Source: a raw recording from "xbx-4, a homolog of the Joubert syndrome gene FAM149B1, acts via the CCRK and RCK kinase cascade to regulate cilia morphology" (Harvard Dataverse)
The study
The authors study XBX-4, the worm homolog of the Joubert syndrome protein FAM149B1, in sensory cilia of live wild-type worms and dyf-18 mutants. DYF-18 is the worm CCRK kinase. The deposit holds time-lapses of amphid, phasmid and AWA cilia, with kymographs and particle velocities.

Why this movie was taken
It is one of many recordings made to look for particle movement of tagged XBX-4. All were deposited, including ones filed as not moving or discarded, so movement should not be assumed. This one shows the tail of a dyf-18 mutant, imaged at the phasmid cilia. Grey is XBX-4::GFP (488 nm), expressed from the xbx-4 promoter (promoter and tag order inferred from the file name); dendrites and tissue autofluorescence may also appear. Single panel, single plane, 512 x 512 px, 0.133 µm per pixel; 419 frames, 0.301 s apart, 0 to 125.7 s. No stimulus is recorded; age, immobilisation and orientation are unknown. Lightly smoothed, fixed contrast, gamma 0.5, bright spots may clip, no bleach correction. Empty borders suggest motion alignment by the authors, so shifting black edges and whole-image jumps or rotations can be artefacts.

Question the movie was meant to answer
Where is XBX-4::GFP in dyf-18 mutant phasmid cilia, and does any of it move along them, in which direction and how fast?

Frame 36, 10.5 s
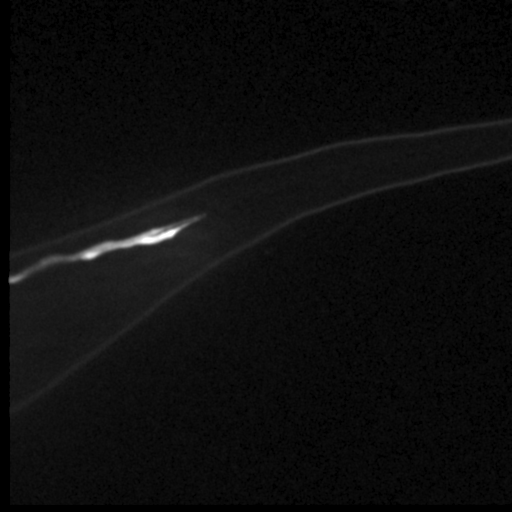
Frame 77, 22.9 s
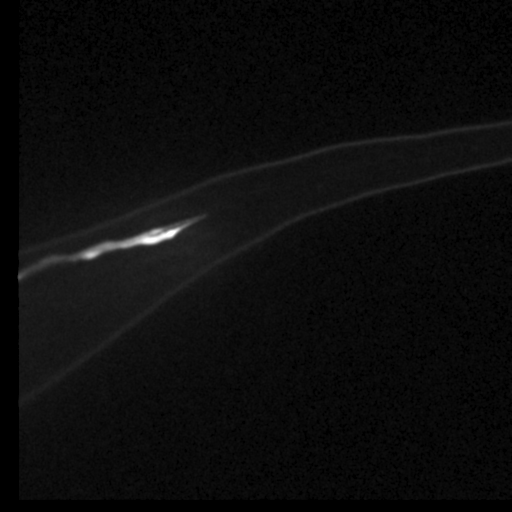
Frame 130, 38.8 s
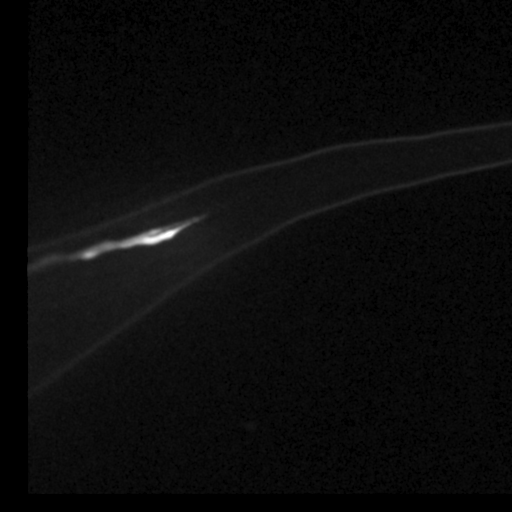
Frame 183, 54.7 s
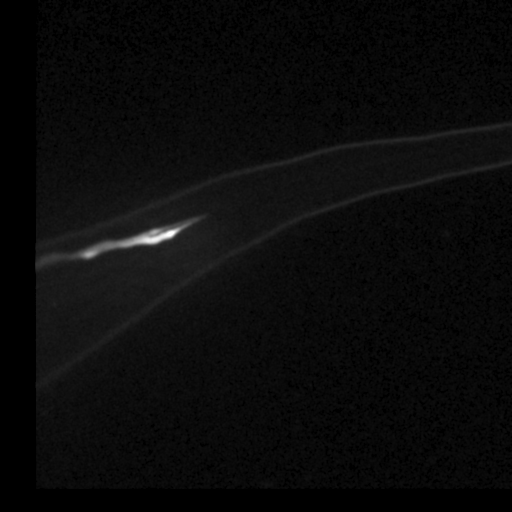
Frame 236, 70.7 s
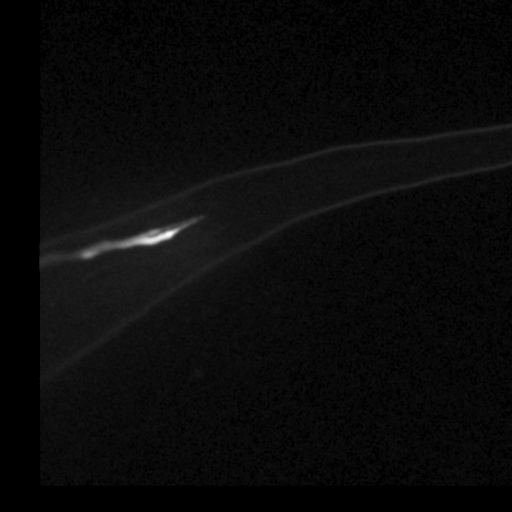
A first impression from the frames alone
XBX-4::GFP particles move tipward unusually slowly without normal DYF-18. The earlier notes record runs at about 3-12, 26-39, 38-48, 66-71 and 103-116 s, at 0.14 to 0.24 µm/s over 1 to 3 µm and only about 5 to 12% above the surrounding signal. The contact sheets are too sparse to show them independently. The shared axis and direction favour motor transport over diffusion. The pace is below the anterograde IFT cited in the notes (0.5 to over 1 µm/s) and lies where fast distal transport would be expected if the point is the distal segment. In related dyf-5 mutants kinesin-II is known to enter distal segments and IFT slows, so a kinesin-II-dominated or hindered train is possible. XBX-4 could also ride something other than a normal IFT train. The notes report a second dyf-18 animal at about 0.4 to 0.5 µm/s, so this animal's condition may contribute.

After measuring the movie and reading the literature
Cilium protein creeps tipward in worms lacking DYF-18
In tail sensory cilia of four out of four worms lacking the kinase DYF-18, small clumps of the Joubert-syndrome-related protein XBX-4 moved toward the tip at about 0.1 to 0.45 micrometres per second, while neither of two normal worms showed clumps moving below 0.35; whether the missing kinase is the cause was not tested.

XBX-4::GFP does move in this dyf-18 tail, and slowly. Two phasmid strands converge into the pointed ending. Spots about 10% brighter than their surroundings leave the bright body and travel tipward in near-straight lines. All five listed runs are there, at 0.10-0.23 µm/s, the one at 66-76 s weak; six more on the upper strand go 0.16-0.30 µm/s. At these speeds tipward power exceeds baseward power 4 to 12 times, against at most 1.9 in time-shuffled data. These runs were picked by eye. A strict automatic detector passed seven tracks, and it often missed planted fast ones, so faster trains are not excluded in this movie.

The authors' alignment slides the frame in nearly the same direction. It cannot explain the late runs: the shift is 0.02 µm/s by 103-116 s, the runs 0.13-0.21. Movie 151, with a still left border, shows such tracks too. The data are a single plane, so projection is not involved.

The movement repeats in four of four dyf-18 animals: about 0.15 µm/s in two of the others and about 0.4 in the third. One strand of movie 193 shows none. Neither of two wild types has a tipward excess below 0.35 µm/s. One (219) has one at 0.35-1.4 µm/s on one strand, which overlaps the fastest mutant (186). The other (223) has no directional signal, though most planted tracks there were found. Clearly slower movement than that one wild-type strand therefore holds in three of four mutants.

What is seen is directed movement. That it is intraflagellar transport, which motor drives it, and that losing DYF-18 slows it are untested: there was no marker, no rescue and no matched control series. Slowed transport through the DYF-18 to DYF-5 pathway is still the likeliest reading, about 65%. The nearest paper I opened says that without DYF-5 the trains travel with kinesin-II, which enters the distal segment; a cited title says the motors slow. The first reader's distal-segment premise is not supported, since the point may be most of a cilium. Kinesin-II alone is expected near 0.5 µm/s (established knowledge), faster than most runs here. Wild-type kinesin-II is this slow only in the first micrometre, and many of these runs are longer.

The authors quantified XBX-4 velocities in phasmids of both genotypes, so they probably know this result; their paper could not be opened. I score it as a further case of known kinase-dependent transport slowing. Only the cargo and the degree of slowing might be new.

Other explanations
1. Alignment or fixed camera pattern drifting tipward (about 2%). For: the alignment shift points tipward and accounts for faint early off-axis texture. Against: late runs are 6-9 times faster than the shift; movie 151, with a still left border in sampled frames, shows the tracks.
2. Focus or tilt change, or bleaching (about 3%). For: the step at 47 s is real, and the left end dims. Against: the step is simultaneous along the strand, and cannot give serial moving spots.
3. Animal condition or immobilisation rather than genotype slows transport (about 20%). For: the 0.15 to 0.45 µm/s spread between animals, no matched controls, one silent wild type. Against: 4 of 4 dyf-18 have it. Untested.
4. Normal slow movement through the transition zone (about 5%). For: wild-type phasmid kinesin-II runs at about 0.1-0.35 µm/s across the first ~1 µm. Against: many runs last 2-3 µm; 0 of 2 wild types show it.
5. Cargo not on IFT, such as vesicles or microtubule growth (about 10%). Untested; no marker.
6. Specifically kinesin-II in the distal segment: untested. Kinesin-II alone is expected near 0.5 µm/s (established knowledge), so 0.1-0.3 µm/s is too slow for simple motor substitution. The point may be most of a cilium: upper strand from bulge to tip is about 55 px, 7 µm (inference).

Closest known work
Nearest opened: PMC4171540, which summarises that in worm dyf-5 mutants the IFT complex travels with kinesin-II, and kinesin-II enters the distal segment. Same pathway; different gene, and no XBX-4. What is left as new is only the cargo and the size of the slowing (XBX-4 at 0.1-0.45 µm/s in dyf-18 phasmids), and the source authors may already report that.
Not opened: Burghoorn 2007 PNAS (PMC1855366; tried), title says dyf-5 mutation reduces kinesin-2 speed in C. elegans cilia; Yi 2018 Traffic (no PMC id found; title), MAK and CCRK kinases regulate kinesin-2 motility in C. elegans cilia, probably the closest of all because CCRK is DYF-18; PMC8692433, the source (tried).
Opened, further away: PMC9391949, DYF-18 acts upstream of DYF-5 and XBX-4 regulates DYF-18, no XBX-4 speeds in passages read; PMC11043347, wild-type phasmid single-molecule IFT, slow only in the ~1 µm transition zone; PMC11217292, dyf-5 mutations suppress hyperactive OSM-3; PMC13126320, behaviour of xbx-4 mutants, no transport data in passages read.

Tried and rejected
- Fixed camera pattern and alignment drift: rejected for late runs and movie 151.
- Baseward movement: no excess on either main strand.
- Could averaging or excerpting create it? Raw data are a single plane, not a projection. My kymographs average about 4 px across the strand and divide by a slow time course (sigma 40 frames); this sharpens contrast but has no preferred direction, and shuffling through the same steps removes the bias. Some runs are already visible in the barely processed kymograph and without re-registration. The hand-measured runs are an excerpt, chosen where tracks were visible, so their speeds are not an unbiased sample.
- Automatic track counting: too conservative and noisy. Its fast calls in dyf-18 (0.8 in 193; 1.0 in 151; 0.6 and 1.3 in 186) and in wild type (1.6 in 223 A; 0.7-1.6 in 219 B; baseward -1.1 in 223 B and -1.2 in 219 A) were not verified as particles.
- Autocorrelation maxima of direction bias at 1.40 (151) and -1.50 (186 B) with the short filter are not treated as transport.
- First slope scan blank beyond 0.9 µm/s; replaced.
- wt_219 cut at frame 180 because of a disturbance at about 57 s.
- No open paper giving dyf-18 IFT speeds found.

